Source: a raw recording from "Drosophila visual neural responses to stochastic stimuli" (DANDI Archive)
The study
The authors image neurons of the motion-detection circuit in the optic lobe of living fruit flies during visual stimulation. They alter ion channel expression in single cell types to ask how the timing of excitatory and inhibitory inputs relates to the speed tuning of the direction-selective T4 and T5 cells.

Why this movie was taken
It is one of many recordings collected to measure visual responses of individual cell types with and without manipulation. This one is a female control fly, no manipulation listed. Tm3 neurons, excitatory medulla inputs to T4, carry GCaMP6f (brighter when calcium rises). Two-photon imaging, 930 nm excitation; one fluorescence panel. The clip is an excerpt (raw frames 1581-2360 of 10105), 0 to 59.69 s, 195 frames, each an average of 4 raw frames (about 0.31 s at the stated 13 Hz; the series header says 3 Hz, taken to be an error), so faster changes are blurred. Lightly smoothed, fixed contrast, enlarged 2x; no bleaching correction. Frames appear already motion-corrected, so jumps or black margins may remain. Horizontal stripes or uniform flicker are probably stray stimulus light. The stimulus during this clip, the scale and the orientation are not recorded. The clip was not chosen for its content and may be uneventful.

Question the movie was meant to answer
Does Tm3 calcium fluorescence change over time during the visual session, and if so where and how fast?

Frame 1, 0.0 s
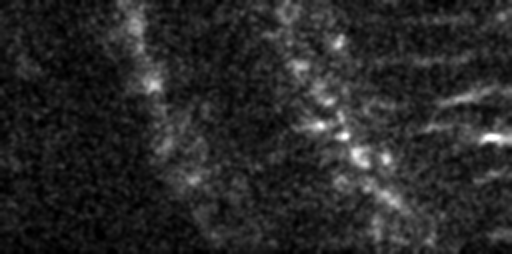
Tm3 neurons carry the ON signal through the medulla of the fly's optic lobe. From other work, photoreceptors inhibit L1 when light increases, so L1 releases less inhibitory glutamate and Tm3 depolarises (PMC6845231). Tm3 receives input mainly in the outer layers M1 and M5, forms terminals in M9-M10, and sends its axon on to the lobula. In M10 its cholinergic output, together with that of Mi1, excites T4 dendrites. T4 combines this fast excitation with inputs of different timing, including inhibition, to compute motion direction. This control recording probes how Tm3's own calcium signal varies under visual stimulation, as a baseline for flies with altered channels.

Here the Tm3 arbors lie in two roughly parallel strata, one dim and diffuse, the other a row of brighter, separate varicosities that probably belong to neighbouring columns. Thin processes beyond the brighter stratum are probably Tm3 axons or connecting neurites. Faint rounded profiles lie outside the diffuse stratum. In another control fly of this dataset, similar ones are brighter and change more slowly than the strata, as cell bodies would. If they are Tm3 cell bodies, the diffuse stratum is M1, the varicosities are M5, and the axons run on toward M9-M10. This remains a guess.

GCaMP6f is well above background in a few varicosities and one neurite segment, and weak elsewhere. One frame cannot separate raised calcium from stronger expression, denser membrane or better focus, so this is a reference state rather than evidence of a response.

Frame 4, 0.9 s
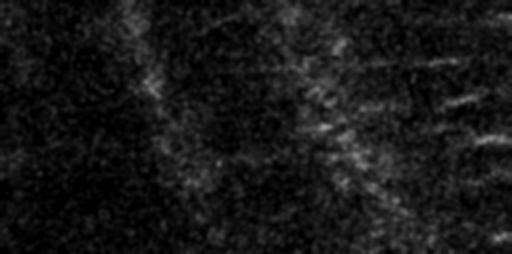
Tm3 calcium is probably falling across many columns at once, as if the cells were recovering from a depolarisation that began before the clip. GCaMP6f signal in both strata and the putative axons holds at 0.3 s, then loses more than half of its excess over the weakest levels by 0.9 s. That pace suits voltage-gated calcium channels closing while pumps and buffers clear calcium, with the indicator's own decay adding a lag. A light decrement could drive this by letting L1 release more inhibitory glutamate, but the stimulus is unknown and the response may simply be adapting.

The axons dim about as much as the varicosities, so the fall involves several compartments of the cell rather than the varicosities alone. Light in the empty tissue also drops, but by far less, so stray light cannot explain the loss. A small focus shift remains possible, because a faint process appears between the strata as the varicosities blur. The starting frame was therefore probably an elevated state rather than a resting baseline.

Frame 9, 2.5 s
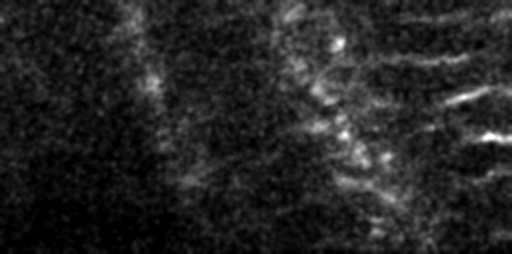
Tm3 calcium stays low until about 1.8 s, then rises quickly in many columns together, as expected if the cells depolarise and open voltage-gated calcium channels. GCaMP6f brightens clearly by 2.2 s and further by 2.5 s. The varicosities, the diffuse stratum and the putative axons all gain about 70-75% over their 1.8 s level. Signal in all these compartments suggests depolarisation spreading through the whole cell, though 0.31 s averages cannot show where it starts.

A light increment over much of the visual field could do this by reducing glutamate release from L1, but the stimulus is unknown. Higher calcium in the terminals would favour acetylcholine release onto T4, which is not measured here. A focus shift may add to the sharpening, but dim and bright strata rising together favours calcium.

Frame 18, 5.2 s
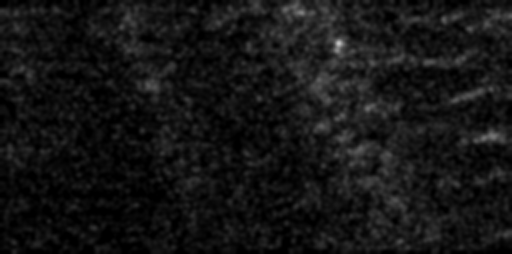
Tm3 calcium seems to fluctuate across many columns rather than hold one sustained response. GCaMP6f signal dips in both strata and the putative axons at 2.8 s, recovers to a second peak near 3.7 s, drops to a plateau from 4.0 to 4.9 s, then falls to its lowest level so far at 5.2 s. Repeated depolarisation and repolarisation, with calcium entering through voltage-gated channels and then being cleared, could produce this, perhaps as changing light alters L1's inhibition of Tm3. Light in the empty tissue, probably stray stimulus light, also swings from moment to moment in these 5 s, so the fly is probably seeing a changing stimulus.

At the 2.8 s trough the axons and varicosities have lost a similar share of their signal, and the axons then recover a little sooner. By 5.2 s the axons have dimmed strongly too, while one isolated varicosity stays distinct. Tissue movement through the focal plane could add to these differences. The abrupt, shared loss between 4.9 and 5.2 s makes focus an alternative worth keeping, although a fall within 0.3 s is not beyond calcium clearance and the indicator's decay.

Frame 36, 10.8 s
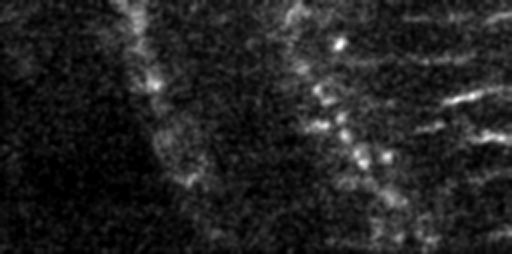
Tm3 calcium probably stays low for about 5 s and then surges across many columns at once. GCaMP6f signal stays weak from 5.2 to 9.8 s, with only slight flickers in a few varicosities, and at 8.9 s even the putative axons nearly vanish. It starts up at 10.2 s, and by 10.8 s the varicosities, axons and diffuse stratum are all bright. The diffuse stratum now resolves into a distinct band, a larger gain than at 2.5 s. The same varicosities and axons reappear in place while the surrounding tissue stays dark, which rules out bleaching or stray light as the cause.

Light in the empty tissue is informative about the stimulus. It swung strongly in the first 5 s, then became steady during this low phase at only a slightly lower mean. If it is stray stimulus light, Tm3 is quiet because the light has stopped changing, rather than because the screen is dark. From other work, Tm3's response to a sustained light step is transient (PMC6845231), so a steady scene would let its voltage-gated calcium channels close. Renewed changes in light, relieving Tm3 of L1's glutamatergic inhibition at each increment, could then produce the surge. The varicosities were hazy around 6.2 s and are crisp now, so a focal change may add to it.

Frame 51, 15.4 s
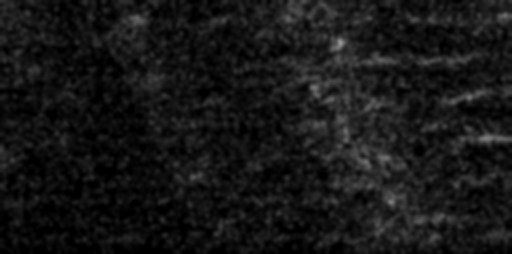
Tm3 neurons hold a raised but fluctuating calcium level for about 4 s, before much of the signal disappears between 14.8 and 15.4 s. GCaMP6f signal in the varicosities and putative axons peaks repeatedly, near 12.5, 13.5 and most strongly 14.5 s, with dips between. Each peak probably reflects renewed calcium entry that clearance then overtakes. The diffuse stratum follows the same peaks and dips, including the one at 14.5 s, but it does not exceed its 10.8 s level, whereas the varicosities and axons do. Tm3's strata therefore seem to weight the onset and the later bouts differently, perhaps through local inputs, channel density or adaptation.

The final loss is fast but within GCaMP6f's range if calcium entry stopped abruptly. Varicosities and axons lose about the same share of their raised signal, three quarters, so a shared fall in calcium is the simpler reading. Faint processes appear between the strata as they fade, and a thin process had crossed the varicosities at 13.8 s, so some tissue movement probably contributes.

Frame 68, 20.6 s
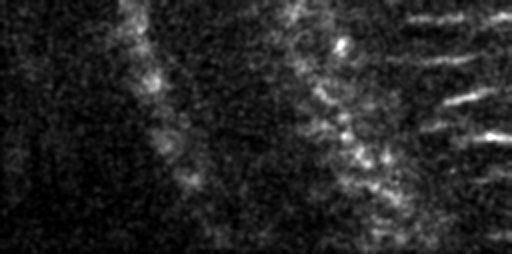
Tm3 neurons probably sit at low calcium for about 5 s and then depolarise together across many columns. GCaMP6f signal stays weak from 16.3 to 20.0 s, apart from a brief flicker in varicosities and thin processes at 18.5 s. By 20.6 s, both strata and the putative axons have brightened sharply within about a second, the same combination as at 10.8 s, while the tissue between the strata remains comparatively dark.

The timing is informative: shared losses near 5 and 15 s and surges near 10 and 20 s suggest roughly 5 s alternating states. Stray light in the empty tissue is again steadier in this low phase than in the raised phase before it, at a similar mean. A repeating stimulus that alternates changing with steady light could impose this, with each light increment reducing L1's glutamate release and letting calcium enter Tm3 through voltage-gated channels. No stimulus record confirms it, and stimulus-evoked movement of the tissue remains possible, though random drift explains such regular timing poorly.

The diffuse stratum's renewed surge also suggests it responds strongly at onset and then fades.

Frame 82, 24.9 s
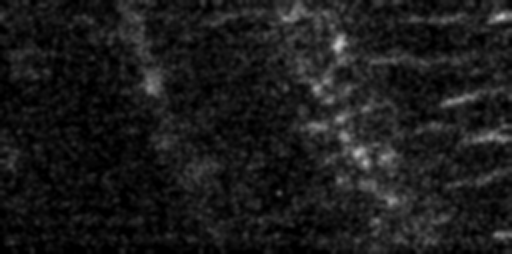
Tm3 calcium stays raised but unsteady after the 20.6 s surge, then declines over the last 2 s. GCaMP6f signal dips across both strata and the putative axons from 21.5 to 22.2 s. At 22.5 s the axons and varicosities rebound above their onset level, dip at 23.1 s, recover partly at 23.4 s and then fade steadily. A changing light input could repeatedly depolarise and repolarise Tm3 within one longer epoch, but this is a guess without the stimulus record.

The diffuse stratum joins the 22.5 s rebound but stays below its onset peak, and by 24.9 s it is weak while varicosities remain distinct. As after 10.8 s, it weights the onset more heavily than the varicosities do, perhaps because inputs or channels adapt differently between layers. Thin processes appearing between the strata mean that tissue tilt or a focus shift could still contribute.

The decline arrives near the expected 25 s, but more gradually and less completely than the 15.4 s drop, so the proposed alternation remains tentative.

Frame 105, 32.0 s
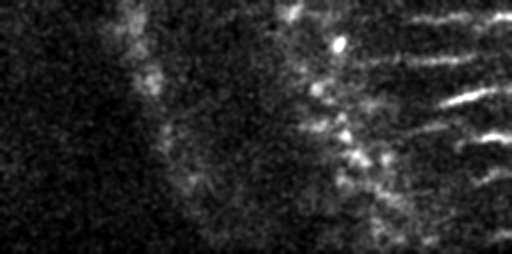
Tm3 neurons pass through another low-calcium phase and then surge again across many columns, close to when a roughly 10 s cycle predicts. GCaMP6f signal is weak by 26.2 s and lowest near 28.3-28.6 s, when even the putative axons nearly vanish. At 30.2 s it jumps within one frame in both strata and the axons. Surges near 10, 20 and 30 s strengthen the case for a repeating stimulus, though stimulus-locked movement remains possible.

The surge has two steps. All compartments rise together by 30.2-30.5 s, dip at 30.8 s, then rise again to 32.0 s. The diffuse stratum is already at its highest in the first step and only regains that level in the second, while the varicosities and axons are at about half of their later gain in the first step and peak in the second. Tm3 was therefore probably depolarised twice, with calcium in the diffuse stratum responding more fully to the first event. Layers may differ in local input, calcium channels or adaptation. Other work finds that the GABA receptor Rdl contributes most to Tm3's light response in layer M1 (PMC6845231), so layer differences are plausible. Stray light falls at the 30.8 s dip and recovers as calcium rises again, which fits a second change in the stimulus.

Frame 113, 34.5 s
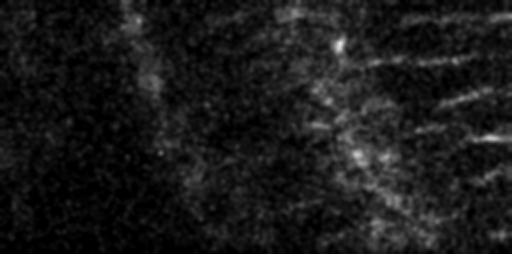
Tm3 calcium falls briefly after its 32.0 s peak, recovers to a second peak as high, then falls again. GCaMP6f signal in the varicosities, diffuse stratum and putative axons dips at 32.6 s, climbs through 32.9-33.5 s and peaks at 33.8-34.2 s. The varicosities and the diffuse stratum return to their 32.0 s level, and the axons regain more than half of what they lost. The same varicosities brighten in place, so renewed depolarisation letting calcium enter through voltage-gated channels is the likely cause.

By 34.5 s both strata and the axons have dimmed sharply, close to the 35 s low phase that the proposed cycle predicts. Clearance alone would have to be fast to cause this within about 0.3 s. Fine processes beside the varicosities also become visible as the varicosities lose contrast, so a focal shift may add to the loss.

The diffuse stratum shares every bout here, so its heavier response at onset does not mean that it falls silent later in the phase.

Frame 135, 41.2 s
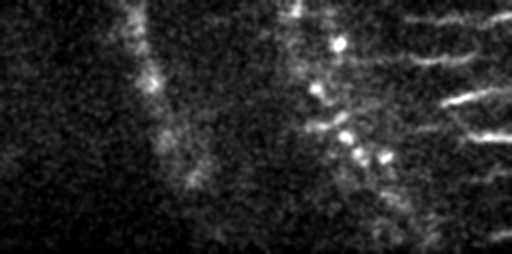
Tm3 neurons complete another cycle of falling and rising calcium, with the fourth surge arriving at 40.0 s as a 10 s repeat predicts. The strata part company before the low phase. The diffuse stratum sinks almost to baseline by 35.1 s, while varicosities and axons brighten again, the axons to one of their highest levels at 35.4 s, and stay raised until they collapse at 36.9 s. Calcium may enter these compartments without the diffuse stratum, through local input or different channels. However, the varicosities are slightly displaced throughout 35.1-36.0 s and thin processes cross between the strata, so a tissue shift that took the diffuse stratum out of focus is an equal alternative.

GCaMP6f signal then stays low everywhere from 36.9 to 39.7 s. The surge again has two steps: all compartments rise together at 40.0-40.3 s, dip at 40.6-40.9 s and rise again at 41.2 s. The diffuse stratum is nearly at its full height in the first step, while the varicosities and axons are moderate there and peak in the second. This repeat of the 30.5-32.0 s pattern makes random focus drift a weaker explanation, and a stratum that responds more fully to the first of two depolarisations fits better than a slow lag. Stimulus-locked movement remains possible.

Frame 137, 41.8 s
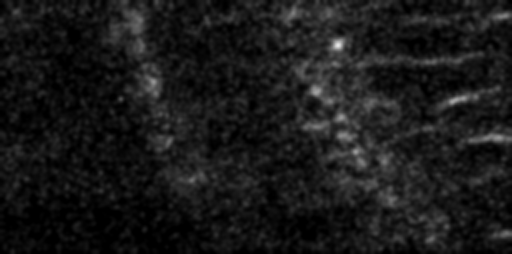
Tm3 calcium probably falls quickly just after its second peak in the fourth surge, as it did after 32.0 s, so the phase opens with brief maxima rather than a plateau. GCaMP6f signal drops in both strata and all the putative axons by 41.5 s. By 41.8 s most varicosities have lost much of their contrast, though the isolated one stays distinct. Rapid closure of voltage-gated calcium channels, with pumps and buffers clearing calcium, could act at this speed, perhaps as L1's inhibition returns or Tm3 adapts.

The axons lose about as large a share of their raised signal as the varicosities, roughly three quarters over 0.6 s, and the diffuse stratum loses somewhat less. The loss is therefore shared across the cell, as expected for falling calcium. Fine processes between the varicosities and axons become more continuous, and a faint loop appears, as the varicosities dim. Calcium clearance should not reveal new neurites, so a small focal shift may contribute.

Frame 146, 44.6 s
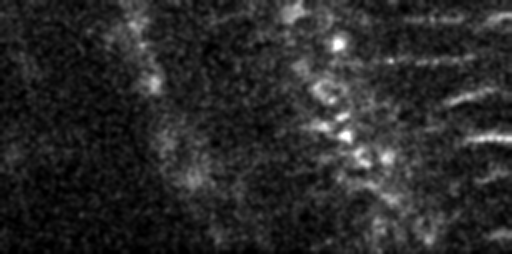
Tm3 calcium probably fluctuates through this raised phase in repeated short bouts rather than decaying steadily from the 40 s surge. GCaMP6f signal recovers partly by 42.5 s, dips, peaks at 43.1 s, fades through 43.7-44.0 s and reaches its highest level here at 44.6 s. The varicosities, the diffuse stratum and the putative axons all follow this sequence. Brief depolarisations, each opening voltage-gated calcium channels before clearance catches up, could produce this, perhaps as the stimulus varies L1's inhibition within a longer epoch.

The diffuse stratum joins the 44.6 s gain but does not return to its 41.2 s height, whereas the varicosities slightly exceed theirs. This again fits heavier weighting of the onset in that stratum. Late rebounds also came at 14.5 and 33.8 s, so one may recur before each low phase, though the 24 s phase lacked a clear one.

One varicosity cluster resolves into a ring at the bright moments, while the faint loop and connecting process seen at 41.8 s are lost by 44.6 s, so focus probably adds to the contrast. The 41.8 s fall was thus one dip within the phase, not a simple decay after a single maximum.

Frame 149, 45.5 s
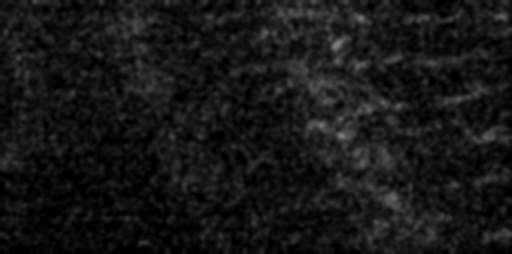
Tm3 neurons enter another low-calcium phase on schedule, with the fifth shared fall arriving near 45 s after those near 5, 15, 25 and 35 s. GCaMP6f signal holds in most varicosities and main axons until 44.9 s, drops clearly by 45.2 s and is weak nearly everywhere by 45.5 s. If Tm3 is no longer being depolarised by light increments, L1's glutamate release would return to a steady level, Tm3's voltage-gated calcium channels would close, and pumps and buffers would clear calcium; less acetylcholine would then reach T4. Stray light in the low phases has been steady rather than absent, so an end to changing light is a better guess than darkness.

A loss this steep over about 0.6 s is within GCaMP6f's range, but a process beside the varicosities becomes clearer as they fade, and the isolated varicosity changes shape, so a focal shift probably contributes.

The diffuse stratum remains partly visible at 45.2 s and fades with the varicosities, so its early loss near 35 s is not a general rule. A late peak just before the fall has now occurred in three of the cycles.

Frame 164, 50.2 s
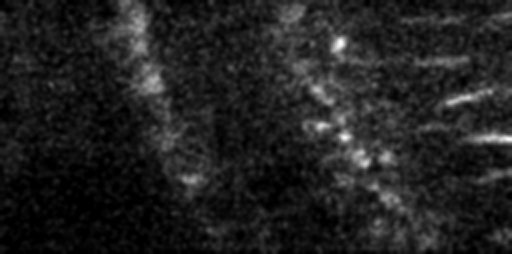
Tm3 neurons stay at low calcium for about 4 s, then depolarise together across many columns, giving the fifth surge on the roughly 10 s cycle. GCaMP6f signal remains weak through 49.8 s, with only flickers in single varicosities, and one frame later both strata and the putative axons are bright, with the diffuse stratum nearly tripled and the varicosities and axons about doubled. Stray light stays steady through the low phase, at a mean only slightly below that of the raised phases. The likeliest driver is therefore a return of changing light, in which increments relieve Tm3 of L1's inhibition and open its voltage-gated calcium channels, rather than a switch from dark to bright. That remains my best guess.

The low phase offers a useful focus check. At 47.1 s a few varicosities are faintly visible in the places they occupy at 50.2 s, but far dimmer. The plane was therefore probably similar there, so a real calcium rise likely explains much of the surge. Focus still wanders, since a broad curved process appears among them at 48.0 s.

Both strata rise in the same frame, so there is no lag between them at this resolution.

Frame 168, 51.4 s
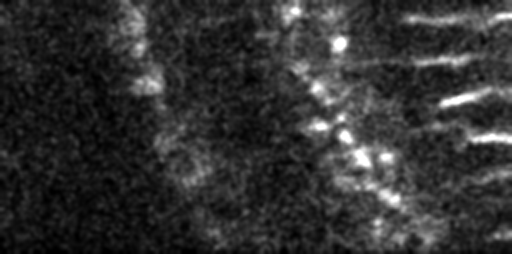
Tm3 neurons open this raised phase with two main calcium rises about 1.2 s apart, the second stronger in the varicosities and axons. GCaMP6f signal falls in both strata and the axons by 50.5 s, recovers slightly in varicosities and axons at 50.8 s, and falls again by 51.1 s. By 51.4 s, within one frame interval, varicosities and axons far exceed their 50.2 s level, and the diffuse stratum also passes its own, but only modestly.

The trough suggests a second depolarisation reopening voltage-gated calcium channels rather than one slowly spreading response. Stray light dips at 50.5 and 51.1 s and jumps at 51.4 s as calcium does, which fits another light change, though the jump is far smaller than the rise in signal. The strata may weight the two events differently through local input, adaptation or channel density. As near 30-32 and 40-41 s, the diffuse stratum responds almost fully to the first event and the varicosities mainly to the second.

The bent pair and its neighbour keep their places at 51.1 s, which favours calcium, although a fine process crossing at 50.8 s indicates some focal movement.

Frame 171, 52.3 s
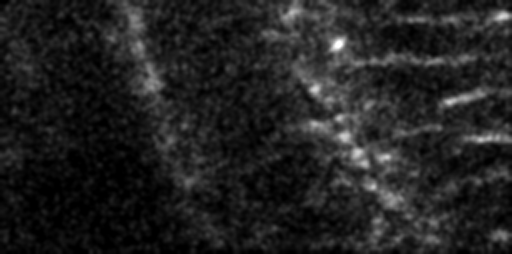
Tm3 calcium reaches its highest level so far across both strata and the axons, then falls within the raised phase, well before the next low phase expected near 55 s. GCaMP6f signal is higher still at 51.7 s, most clearly in the axons, then drops through 52.0 to 52.3 s. If calcium entry through voltage-gated channels slackens, as Tm3 adapts or L1's inhibition partly returns, clearance by pumps and buffers plus the indicator's own decay could produce a fall over about 0.6 s.

Most varicosities, including the bent pair, and the main axons dim in place with little change in shape, so falling calcium is a better explanation than focus for most of this loss. A thin process near the isolated varicosity becomes more continuous as the others fade, so a small shift still contributes.

The varicosities and the diffuse stratum each lose about half of their raised signal and the axons slightly more, so calcium clears at a similar pace in all three compartments here.

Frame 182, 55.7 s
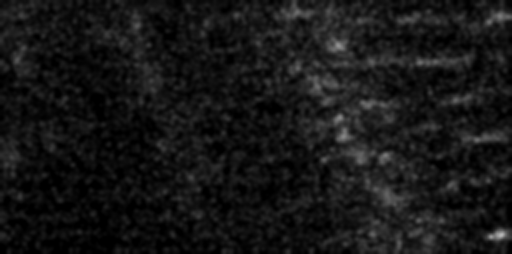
Tm3 neurons fire two more calcium bouts before the next low phase arrives near 55 s, the sixth shared fall on the roughly 10 s cycle. GCaMP6f signal rises by 52.6 s and holds to 53.2 s, drops abruptly at 53.5 s, peaks again at 54.2 s in varicosities, axons and the diffuse stratum alike, then falls steeply by 55.1 s. The main peaks since 50.2 s are 0.9-1.5 s apart, with a smaller bout at 50.8 s, so they look irregular rather than like a fixed rhythm. Stray light dips at 53.5 s and returns at 53.8 s, just before the 54.2 s peak, so changing light that modulates L1's inhibition across many columns is a likely driver, though a guess.

Many varicosities dim in place by 55.1 s, which favours calcium clearance after channels close. A curved process appearing beside them at 52.9 s shows that focus still shifts.

A late peak now precedes the fall in four cycles. The diffuse stratum nearly disappears by 55.7 s while varicosities and several axons remain faintly visible, so the compartments do not fade as evenly here as at 52.3 s.

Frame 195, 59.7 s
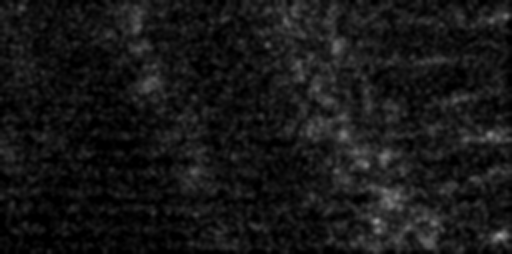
Tm3 neurons spend this interval in the low-calcium phase expected after 55 s, and have not clearly left it when the clip ends. GCaMP6f signal in the varicosities stays weak, with a small recovery near 56.6-56.9 s, and is faintest at 58.8 s. The putative axons also sink to baseline. Stray light is much steadier than in the raised phase just before, at a slightly lower mean, as in the earlier low phases. A linear process linking varicosities at 56.3-56.9 s, and another near the axons at 57.8 s, suggest that focus shifts shape part of this.

By 59.7 s, several patches of the diffuse stratum, many varicosities and the axons brighten modestly in their earlier places. This rise is no larger than the flicker at 56.9 s, which came to nothing. The timing fits a sixth surge near 60 s on the 10 s cycle, but the earlier surges were far larger within a frame or two, so an onset cannot be claimed here. The light-driven mechanism remains a guess without the stimulus record.

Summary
Tm3 neurons carry the ON signal. From other work, light reduces L1's glutamatergic inhibition, Tm3 depolarises, calcium enters, and cholinergic terminals excite T4. Here Tm3 calcium, reported by GCaMP6f, alternated between raised and low phases of about 5 s across many columns. Raised phases began at 10.2, 20.3, 30.2, 40.0 and 50.2 s and ended near 5, 15, 25, 35-37, 45 and 55 s. They contained shorter bouts shared by varicosities, diffuse stratum and putative axons. Light in the empty tissue, probably stray stimulus light, fluctuated strongly in raised phases and was steady, at a slightly lower mean, in low ones. Changing versus steady light is therefore a better guess for the driver than light versus dark. The same 10 s cycle appears in two other control flies, so it is unlikely to be this animal's own rhythm. Layers remain unassigned; M1 for the diffuse stratum and M5 for the varicosities is one guess.

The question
Yes, fluorescence changes, in all three compartments. It roughly doubles in raised phases and repeats about every 10 s, with no sign of bleaching. Onsets take 0.3-1 s and falls 0.3-1 s or slightly longer, so averaging may hide faster kinetics. Varicosities mostly change in place, as at 51.7-52.3 s, which favours calcium, but focus and small shifts contribute, notably around 35-36 s. The shared cycle and the link to stray light make a visual response likely. Without stimulus times, the movie cannot prove it or show which light change drives each bout.

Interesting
1. The diffuse stratum responds more fully to the onset. In the surges at 30, 40 and 50 s, two rises came about 1-1.5 s apart. The diffuse stratum was near its second-bout height in the first, while varicosities and axons peaked in the second. All began in the same frame, so this is different weighting rather than a lead. Other work finds layer-dependent receptor contributions in Tm3 (PMC6845231). Confidence is moderate. Faster imaging with a calcium-insensitive red marker would test it.

2. Bouts within raised phases are tied in time to stray-light changes: calcium tends to rise with brightening and to fall 0.3-0.6 s after bright moments. In another control fly with slow 2 s steps, calcium was higher in the halves with less stray light, so the polarity seen by the eye is unresolved. Confidence is moderate for the link and low for the sign. Aligning raw frames to the stimulus would settle both.

3. From 35.1 to 36.6 s varicosities and axons stayed bright while the diffuse stratum was near baseline. This may be compartment-specific calcium, but the tissue was slightly displaced then. Confidence is low. Volumetric imaging would separate calcium from movement.

